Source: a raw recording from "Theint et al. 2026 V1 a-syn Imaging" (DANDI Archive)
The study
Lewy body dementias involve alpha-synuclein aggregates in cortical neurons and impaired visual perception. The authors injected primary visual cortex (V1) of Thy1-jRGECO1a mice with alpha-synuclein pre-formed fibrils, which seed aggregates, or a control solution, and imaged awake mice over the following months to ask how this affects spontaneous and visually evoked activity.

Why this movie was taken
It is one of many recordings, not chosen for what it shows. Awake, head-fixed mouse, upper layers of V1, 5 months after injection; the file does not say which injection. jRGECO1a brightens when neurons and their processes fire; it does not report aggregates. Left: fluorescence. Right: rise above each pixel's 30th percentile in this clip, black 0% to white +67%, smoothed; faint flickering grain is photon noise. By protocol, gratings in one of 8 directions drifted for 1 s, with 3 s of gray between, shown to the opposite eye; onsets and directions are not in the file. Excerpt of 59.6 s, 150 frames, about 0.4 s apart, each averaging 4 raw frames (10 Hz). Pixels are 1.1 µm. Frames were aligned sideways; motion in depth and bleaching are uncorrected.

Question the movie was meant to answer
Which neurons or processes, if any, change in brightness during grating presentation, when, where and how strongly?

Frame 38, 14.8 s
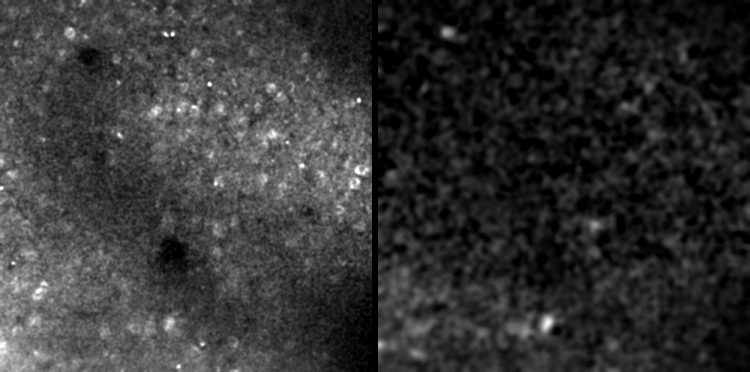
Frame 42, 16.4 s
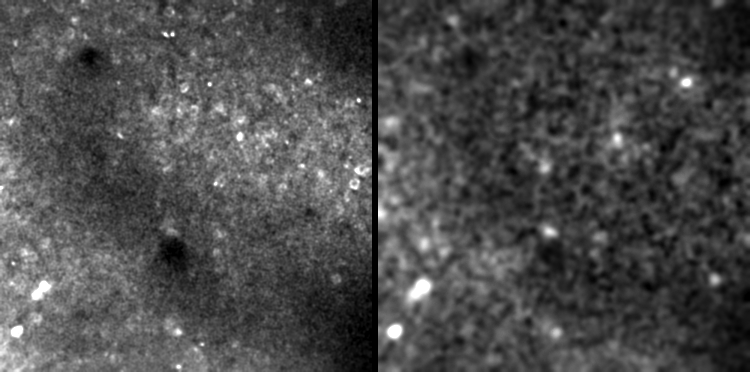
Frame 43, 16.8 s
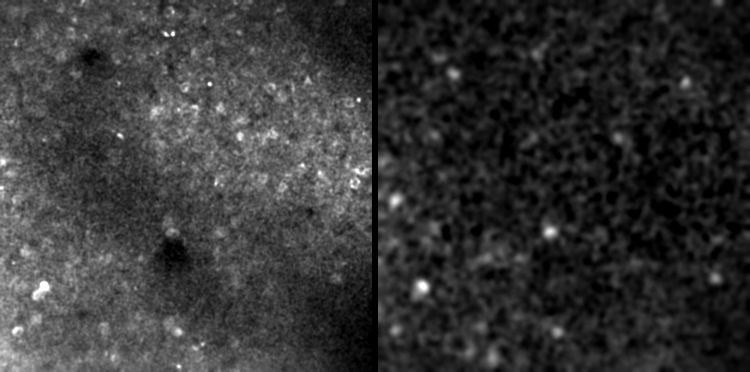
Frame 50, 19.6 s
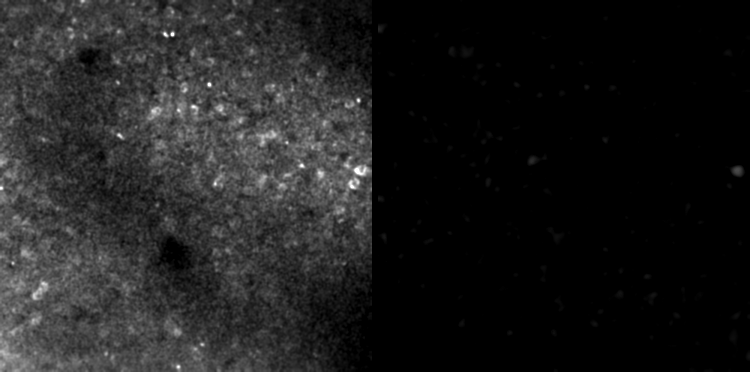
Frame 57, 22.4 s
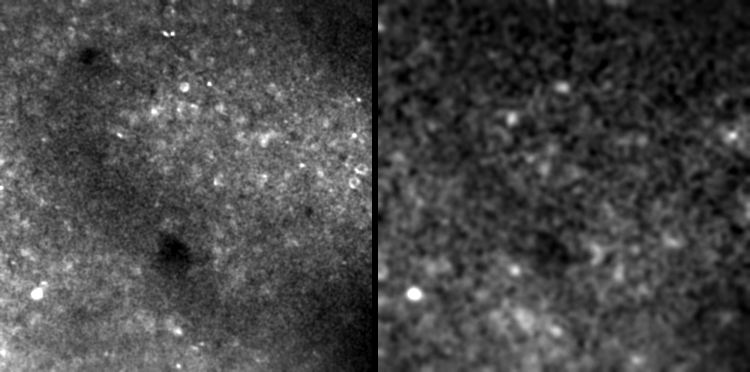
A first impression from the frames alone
Candidate grating-offset neuron: the corner cell fires mainly after the predicted grating ends. Frames: a site at nearly the same corner position is raised at 11.6 s, at the map ceiling at 16.0-16.4 s, strong at 35.2-35.6 s and raised at 43.6-44.0 s; the notes report a corner cell again at 51.6-52.0 s (identity less certain). Against the 4 s beat (2.4 s + 4 s steps), most of these fall about 0.8-2.0 s after predicted onset, around or after the end of a 1 s grating. It stands out little in windows the neuropil follows, such as 14.8 and 18.4 s. Weaker rises at 34.0 and 49.2 s do not fit. The notes called these events spontaneous or late one by one and never compared their phase. Known: some V1 neurons respond to stimulus offset. Inference: an offset or slow, delayed response would also place the start of the large 15.6-16.4 s event near a grating offset.

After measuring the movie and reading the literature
Corner neuron may fire after gratings end; unproven
One nerve cell at the edge of the picture lit up eight times in a minute, five of them around when a moving pattern should just have ended, but that is too few, and too sensitive to how it is counted, to show that the cell signals the end of the pattern.

What cannot be shown comes first. Grating onsets, offsets and directions are not in the file, the full recording is not supplied, and the cell could not be found in the same mouse's other movies. After correction for choosing one cell among 39 active ones, timing this late is expected somewhere with probability 0.18. So whether this is an offset neuron cannot be told.

The cell itself is real. A ring-shaped soma near the lower-left corner brightens eight times, and every difference image falls on the same ring within about 2 pixels, including 51.6-52.0 s, whose identity was in doubt. Peaks are about 0.25-0.57 dF/F above local neuropil, against noise of 0.05; clipping makes the largest ones lower limits.

The stimulus clock is inferred. Field brightness beats at about 4 s in five of five grating movies and not in the one black-screen movie, so the beat is very probably visual. Here it is brightest in frames starting at phase 2.4-2.8 s, suggesting onset near 2.0-2.4 s. On that clock the cell is quiet at the field's peak, and five of its eight events begin at 3.2-3.6 s, around or just after the end of a 1 s grating. The 24.0, 33.2 and 49.2 s events do not fit, and nine of fourteen trials have no such event. The first reader's description holds.

Locking is fragile. With the window fixed, p is 0.02; with any phase allowed, 0.13-0.16. Changing region size, neuropil factor or threshold moves the late share from 2 of 13 to 5 of 6. On the other side, no other active cell in this movie, and none of 61 under a black screen, meets the same criterion in that window.

An offset group elsewhere would make it more plausible. One of four other grating movies, from another mouse, has one at suitable timing that repeats across odd and even trials. A second has late cells, but about 2 s after its field peak. In this movie neither event counts nor cross-validation show a late group.

Depth motion cannot make a compact ring, though several onsets follow field dips by 0.8-3.2 s, so arousal may contribute. Indicator decay, 110-180 ms (PMC6181368), is too short to explain the delay. Frame averaging blurs onset by 0.4 s, and a one-minute excerpt favours chance clusters.

I favour chance timing of spontaneous bursts (55%) over an unreliable offset response (35%). The preprint was unreadable, the injection is unstated, and offset neurons are a known kind; interest is low.

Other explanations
1. Spontaneous or state-linked bursts, chance phase, about 55%. For: three off-phase events, 5.6-5.7 s period, corrected probability 0.18. Against: 0 of 61 black-screen cells cluster this way in this window.
2. Delayed response to the grating itself, about 8%. For: onset is inferred, frames last 0.4 s. Against: Thy1-jRGECO1a half-decay of 110-180 ms is too short to make a lag near 1 s, though it is a decay, not a rise time.
3. Motion in depth, about 2%. For: four of eight onsets come 0.8-3.2 s after a field-wide dip (11.6, 33.2, 49.2 and 51.6 s) and 35.2 s comes 3.2 s after one; rebound or arousal may contribute. Against: compact ring above its surroundings; 15.6, 24.0 and 43.2 s follow dips by 4.4-11.2 s. 
4. Merged cells: excluded by centroids.
5. Shared ensemble: best partner 0.43 against a shifted 95th percentile of 0.40; borderline.

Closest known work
Nearest opened: PMC6181368 (passages). Same: Thy1-jRGECO1a mice, V1 layer 2/3, eight-direction drifting gratings. Differs: cells were selected by a rise during the stimulus; no offset cells in the passages read. Left as new: at most one cell with a suggestive phase, which is not a finding.
PMC5519560 (passages): neuropil follows gratings more reliably than somata; matches the field beat against an unreliable soma; no offset analysis in the passages read.
PMC7237886 (opened, no offset passage returned): abstract mentions responses before, during and after a stimulus; reward design.
PMC10849505 (passages): V1 timing and omitted stimuli; 'offset' there means an analysis delay.
PMC8643497 (passages): alpha-synuclein seeding and cortical imaging; no visual offset.
PMC7092962 (opened, no match). PMC9072422 (not opened; abstract opening): ON/OFF domains in mouse V1.
That some V1 neurons fire at stimulus offset is established knowledge; no paper opened here demonstrates it.

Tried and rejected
Against the reading: setting dependence, 2 of 13 to 5 of 6 late; selection correction 0.18; phase-free tests 0.13-0.16; no population excess or cross-validation at the late phase; stronger 5.6-5.7 s period; dips before several onsets. Could not do: register the cell in other sessions; fix onset from the recording clock, where field peaks agree only broadly. Dropped: rec_16236240 as support, because its late cells are about 2 s after the field peak. Rejected: merged or drifting ROI.
Could processing produce it? Averaging four raw frames blurs onset by up to 0.4 s and cannot separate late-during from just-after the grating. The excerpt (59.6 of 150 s, 14 complete trials) could make a chance cluster. Clipping limits amplitudes and may shift threshold crossings. None of these makes the ring or its brightening.

